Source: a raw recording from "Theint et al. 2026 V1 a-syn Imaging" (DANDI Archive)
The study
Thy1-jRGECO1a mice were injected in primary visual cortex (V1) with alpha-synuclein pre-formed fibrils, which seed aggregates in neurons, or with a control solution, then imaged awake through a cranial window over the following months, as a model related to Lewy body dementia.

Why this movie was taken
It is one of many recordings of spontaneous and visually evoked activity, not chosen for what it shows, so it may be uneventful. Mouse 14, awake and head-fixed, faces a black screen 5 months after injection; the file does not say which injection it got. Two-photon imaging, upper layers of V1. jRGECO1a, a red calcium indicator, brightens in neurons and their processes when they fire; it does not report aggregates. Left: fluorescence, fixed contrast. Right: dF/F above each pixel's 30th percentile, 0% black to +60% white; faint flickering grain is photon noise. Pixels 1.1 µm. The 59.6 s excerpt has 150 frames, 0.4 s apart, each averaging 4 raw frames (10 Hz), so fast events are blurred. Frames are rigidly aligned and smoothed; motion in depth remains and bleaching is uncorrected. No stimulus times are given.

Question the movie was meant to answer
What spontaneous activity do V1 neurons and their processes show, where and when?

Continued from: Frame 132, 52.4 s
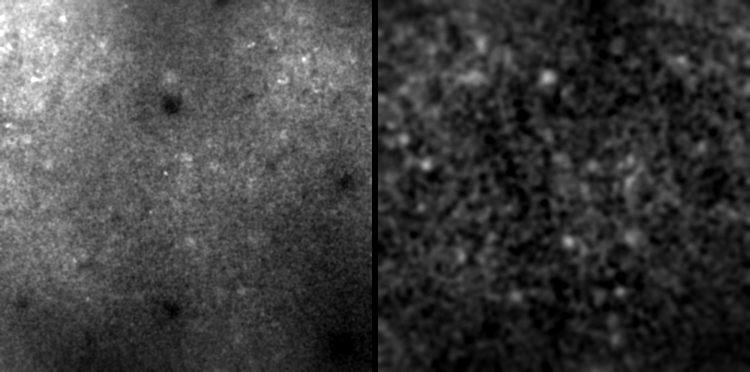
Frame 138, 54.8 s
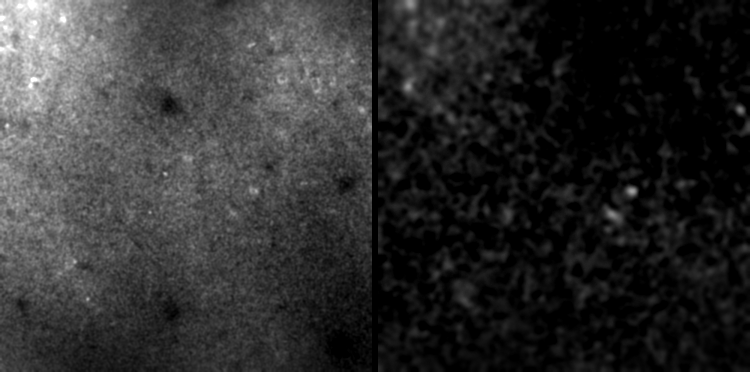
V1's rise faded, then the network gave one sharp field-wide pulse and sank back to low activity. By 52.8 s neuropil had fallen, yet the neuron above the upper vessel was still dimly raised, and a trace remained at 53.2 s; it probably fired for most of a second. A cell below centre also outlasted the neuropil by one step, and the far-corner cell brightened again at 52.8 s. A disc right of centre stood out only at 52.8 s; a single burst would look like this, although focus is possible.

At 53.6 s neuropil brightened everywhere within 0.4 s, from about 5% to 14%, most on the side of the brightest tissue and least along the lower edge, and few cells exceeded it. Only the rise at 46.0 s was stronger. The upper vessel stayed compact and outlines changed little, so shared input is the likelier cause. About half the signal remained at 54.0 s, and it was down to about 4% by 54.4 s. Three spots stood out opposite the brightest tissue at 54.0 s; two persisted weakly at 54.4 s.

By 54.8 s two neighbouring cells right of centre lead. One sits where a cell was active from 47.2 to 48.4 s, so it has probably fired again. Several clear rings in the far upper corner show almost no dF/F, so those neurons are probably near rest.

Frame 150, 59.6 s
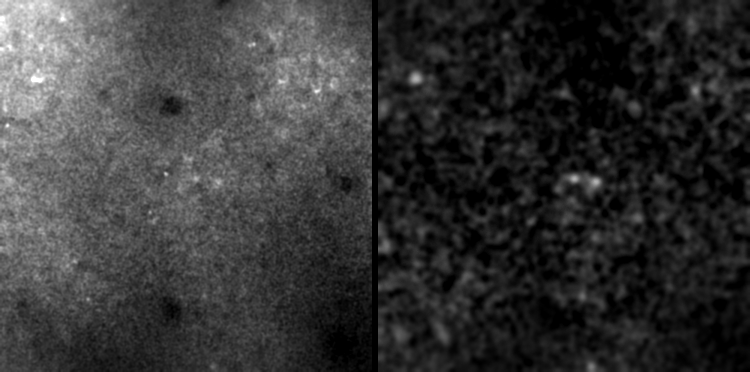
V1 gave one last slow rise, fell to low activity, and ends with weak activity building again. One of the two cells right of centre stayed bright at 55.2 s, dimmed at 55.6 s and was near rest by 56.0 s; that is too long for one short burst to clear, so it probably fired repeatedly. Neuropil climbed from 56.0 to 57.2 s and stayed raised until 58.0 s, sparing mainly the upper region away from the brightest tissue. The rings there were sharp and the upper vessel compact, so input reaching only part of the field is plausible.

A neuron below centre was active at 56.4 to 56.8 s, quiet at 57.2 s, and dominated at 57.6 to 58.0 s with a matching raw disc, then dropped by 58.4 s; this suggests two bouts of firing. A compact spot near the lower edge rose at 57.2 s and held its level until about 58.8 s, outlasting the neuropil, and is probably a cell firing repeatedly. At 59.2 s a cell in the far upper corner flashed for one step.

By 59.6 s two neighbouring central spots lead, probably cells. One matches the central member of the group that fired together at 1.2 and 24.4 s, now active without its partners.

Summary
Excitatory neurons in upper V1 admit calcium when they spike. jRGECO1a binds it and brightens cell bodies, and also the neuropil, where many axons and dendrites are summed. In this awake mouse, near-silence (7.6, 14.8, 18.4, 28.8, 32.4 s) alternated with broad neuropil rises that usually lasted under two seconds. They peaked near 3.2, 11.2, 14.0, 20.4, 30.0 and 33.2 s; activity then stayed higher from about 35 to 47 s, with peaks at 38.8 s and, strongest of all, 46.0 s, and later peaks at 50.4, 53.6 and 57.2 s. Cells brightened for 0.4 to 2 s, alone or in small groups, some of which recurred. Shared recurrent, long-range or arousal-linked input could produce this pattern. Fast drops do not argue against neural activity: somatic signal halves in 0.11 to 0.18 s in Thy1-jRGECO1a mice (PMC6181368). The fine pattern of cells and vessels stayed the same through the rises and falls of the first 35 s, and vessel lumens brightened less than the tissue around them. At 36.0 s the plane did shift and did not fully return, and it moved again at 46.4 s, so cell signals after 36 s are less certain.

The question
The movie answers the question in part. Sparse neurons fire briefly across the field, against neuropil that rises broadly or on one side. Three cells about 150 to 230 µm apart fired together at 1.2 and 24.4 s and more weakly at 35.2 s; two adjacent central cells fired together at 8.4, 21.2 and 28.4 s, at low neuropil. Single neurons also recurred: a ring at 16.4, 20.0, 22.4 and 30.4 s, a cell between it and the centre at 30.8, 37.6 and 45.2 s, and one toward the far edge at 40.4, 46.4 and 50.4 s. Evidence for processes is weaker: thin lines at 0.0 and 48.8 s and a beaded streak at 30.8 s, all probably dendrites. Neuropil activity is the likelier cause of the early broad rises, although small depth shifts cannot be excluded. The effect of the injection cannot be judged.

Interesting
1. Small groups recurred within a minute. The three-cell group was far more correlated than time-shifted traces (mean correlation 0.76, against about 0.4 at most by chance), and ensembles are known in spontaneous V1 activity (PMC8376248). The groups were chosen after viewing, so confidence is moderate. Longer recordings with a static structural marker would test whether they persist.

2. Neuropil rose or fell first on different sides: mainly beside the brightest tissue at 18.8 to 19.2 s, but on the opposite side at 29.2 s. In other V1 recordings neuropil fluctuations are coherent over at least 200 µm, less so in quiet wakefulness (PMC5519560), so one-sided pulses may mark separate inputs. Confidence is low to moderate. Pupil and running records would help.

3. The largest rise, at 46.0 s, took over a second to decay, whereas that at 14.0 s was gone in 0.4 s. Input may sometimes stop abruptly and sometimes fade. Confidence is low, because the plane moved at 46.4 s. Faster, depth-corrected imaging would separate these.

